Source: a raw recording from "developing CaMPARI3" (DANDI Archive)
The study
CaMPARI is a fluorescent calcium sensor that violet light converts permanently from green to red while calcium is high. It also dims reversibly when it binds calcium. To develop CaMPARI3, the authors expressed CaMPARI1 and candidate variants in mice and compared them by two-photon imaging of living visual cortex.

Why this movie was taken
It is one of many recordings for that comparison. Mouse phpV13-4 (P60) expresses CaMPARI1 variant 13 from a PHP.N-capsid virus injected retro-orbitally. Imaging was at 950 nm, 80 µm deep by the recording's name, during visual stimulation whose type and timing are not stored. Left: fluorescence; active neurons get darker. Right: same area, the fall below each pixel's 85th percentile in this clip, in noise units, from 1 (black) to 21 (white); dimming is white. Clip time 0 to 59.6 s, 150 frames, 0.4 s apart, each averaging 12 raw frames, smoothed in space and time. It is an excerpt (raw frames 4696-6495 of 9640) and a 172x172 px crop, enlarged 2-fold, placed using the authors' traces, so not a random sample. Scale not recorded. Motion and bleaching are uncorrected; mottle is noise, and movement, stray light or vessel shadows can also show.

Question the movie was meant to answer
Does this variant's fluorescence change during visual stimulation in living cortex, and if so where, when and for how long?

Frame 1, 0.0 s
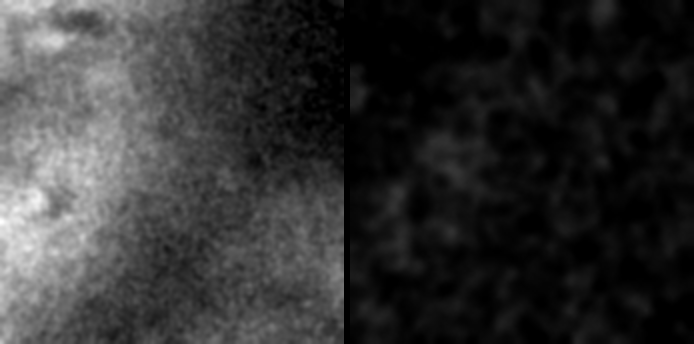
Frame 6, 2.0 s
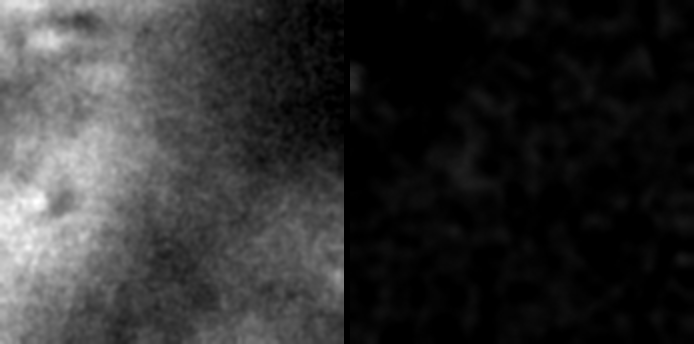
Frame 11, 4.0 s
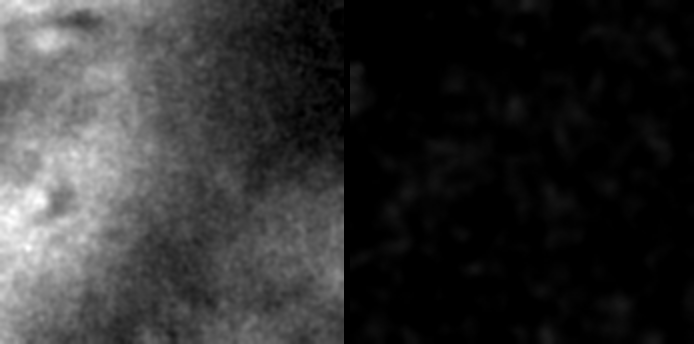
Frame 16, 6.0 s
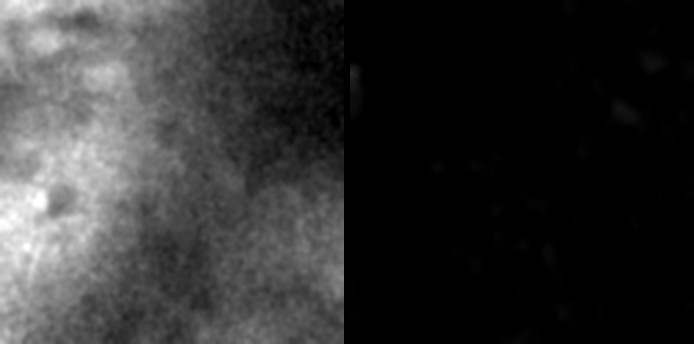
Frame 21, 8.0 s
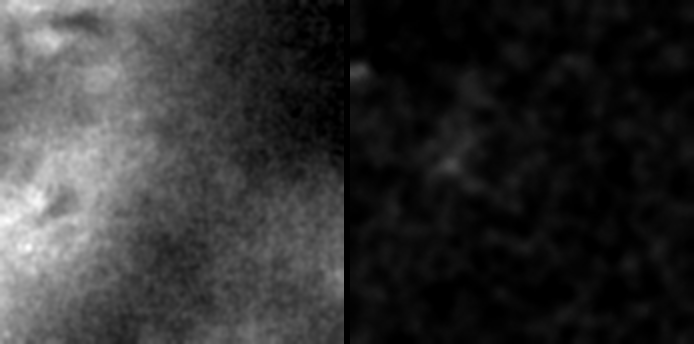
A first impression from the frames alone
The neuropil dims together about every 8 s, with no stored stimulus timing. Seen: faint mottle spreads across the dimming map near 8, 16, 32, 40, 48 and 56 s, more weakly near 24 s, and almost vanishes between (for example 6.0, 18.4, 30.4, 37.2 and 50.8 s). By the earlier notes, raw fluorescence falls 1 to 5% and recovers in two to four seconds. Known: this sensor dims reversibly when it binds calcium, and layer 1 is mostly dendrites and axons. Inference: shared visual input is the best single explanation, and a compartment without resolvable cell bodies would then carry the variant's most repeatable response. Stimulus-locked motion or blood absorption could follow the same rhythm.

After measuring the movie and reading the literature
Whole field dims on a hidden stimulus clock
In two recordings from one mouse, the whole imaged patch of visual cortex darkens by a few per cent at the same point of an 8-second clock (7 of 7 cycles in each), which fits a published 4 s grating plus 4 s grey schedule and is most likely an ordinary visual response, but whether calcium or blood absorption causes it is untested.

First, what is missing: stimulus times are not stored, no calcium-insensitive protein was imaged, and only 1,800 of 9,640 frames were available. The cause of the dimming is therefore untested.

Visual cortex seen through CaMPARI should darken when its axons, dendrites and cells take up calcium. The field-wide darkening that the first reader saw is real. Mean fluorescence falls by roughly 1 to 7% near 8, 16, 24 (weak), 32, 40, 48-49 and 56 s, in step across the field (block correlation 0.90). It falls in 7 of 7 cycles against 1 of 7 half a cycle away, even without the quadrant that holds the selected bright spot. The rhythm is not clean: other dips appear at 27, 43 and 59 s, and cycle sizes differ about tenfold.

Raw frame numbers count from recording start, so timing can be compared. A second recording of the same mouse at 120 um also falls in 7 of 7 cycles, at the same point of a 240-frame clock. The traces correlate 0.65 at equal frame number (surrogate p=0.0022) and oppose each other half a cycle away. Closely similar published methods use 4 s gratings in 8 directions with 4 s grey in some recordings. Eight directions, five repeats and 8 s make 9,600 frames, against 9,640 recorded. Stimulus locking is thus the best inference in this mouse, about 90%.

It does not clearly extend further. In four other mice the count is 17 of 28 cycles, no recording exceeds autocorrelated noise (p 0.08-0.38), and the joint result depends on the template (p 0.011 or 0.14). I chose the phase after seeing those plots, so I claim nothing beyond one mouse.

What darkens? Lateral motion does not follow the dips, and dip depth grows with brightness, which excludes a simple light leak. Axial motion is not excluded. Calcium and blood absorption predict the same sign, and plain GFP in visual cortex dims to gratings (PMC12119086). Early minima, 0.6-1.4 s after an inferred onset, favour calcium only softly; I put it at 65%.

Neuropil is not shown to be the most repeatable compartment. The nearest known result, PMC5519560, already reports reliable, coherent grating-driven neuropil calcium signals in mouse V1; only the dimming indicator and shallower plane are new. No CaMPARI3 paper was found.

Decisive tests: fold all 9,640 frames, check direction tuning over the repeats, and image a calcium-insensitive fluorophore on the same schedule.

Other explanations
1. Blood absorption at grating onset, wholly: about 22%; partial contribution likely. For: right sign; GFP in V1 dims on gratings under two-photon imaging, often with sizes comparable to activity sensors (PMC12119086); the dip is field-wide and nearly uniform. Against, weakly: minimum about 0.6-0.7 s after the inferred onset at 80 um (phase 138) and 1.4 s at 120 um (phase 162), early for vessel dilation, but onset is itself inferred and I found no published latency. Locally dark, vessel-like pixels dim no more than others; this is neutral, since overlying surface vessels would also give a smooth effect.
2. Simple light leak from the monitor: under 2% (dip scales with brightness; the related methods used a blue screen filter).
3. Movement: lateral under 3%; axial or startle-like about 6%, not measurable here, and contrast follows fluorescence.
4. Respiration, vasomotion or anaesthetic rhythm unrelated to the stimulus: about 7%. Agreement in phase between two recordings is unlikely by chance (p=0.0022), but this is one mouse and one pair, and weak results elsewhere leave it open.
5. Noise or display scaling: excluded.

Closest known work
Nearest: PMC5519560 (opened in passages): grating-driven neuropil calcium responses in mouse V1, more reliable than nearby cells, highly correlated across at least 200 um. Same phenomenon; differs in indicator (OGB, GCaMP6s, which brighten) and depth (150-250 um). Left as new: only the indicator and its reversed sign, and a shallower plane, in one mouse.
PMC9871923 (opened in passages): CaMPARI1 and 2 cells in V1 dim during gratings at 950 nm; median peak -0.105 for CaMPARI1. Differs: cells, local AAV, no variant 13.
PMC12119086 (opened in passages): GFP in V1 dims on gratings through blood; the main caution.
PMC10570384 (opened in passages): timing match only.
PMC6202339: abstract seen in search only, not opened.

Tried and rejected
Rejected: lateral motion; simple light leak; display scaling; selection of the crop and excerpt on a local dip (the lock survives leaving out that quadrant, 7 of 7; field-wide phase was not a selection criterion). Averaging 12 frames and 0.4 s smoothing blur onsets and correlate neighbouring frames but cannot make an 8 s period.
Withdrawn: replication in four other mice (17 of 28 cycles; AR(2) p 0.08-0.38; joint p 0.14 with one template). Single-recording phase ranks were 0.05-0.35.
Not supported: neuropil as the most repeatable compartment. At 120 um blobs and matched neuropil have similar amplitude (-7.1, -7.4%) and CV (0.40, 0.38); at 80 um CV 0.77 and 1.06, all neuropil pooled 0.71. Blobs are not verified somata.
Not explained: the extra dips, whose minima lie just before 240k, so grating offset fits poorly. 241 frames fits single clips as well as 240. Spatial patterns hardly repeat between cycles at 80 um (r 0.04) and modestly at 120 um (0.33). Offset-corrected percentages rest on a fitted camera offset.

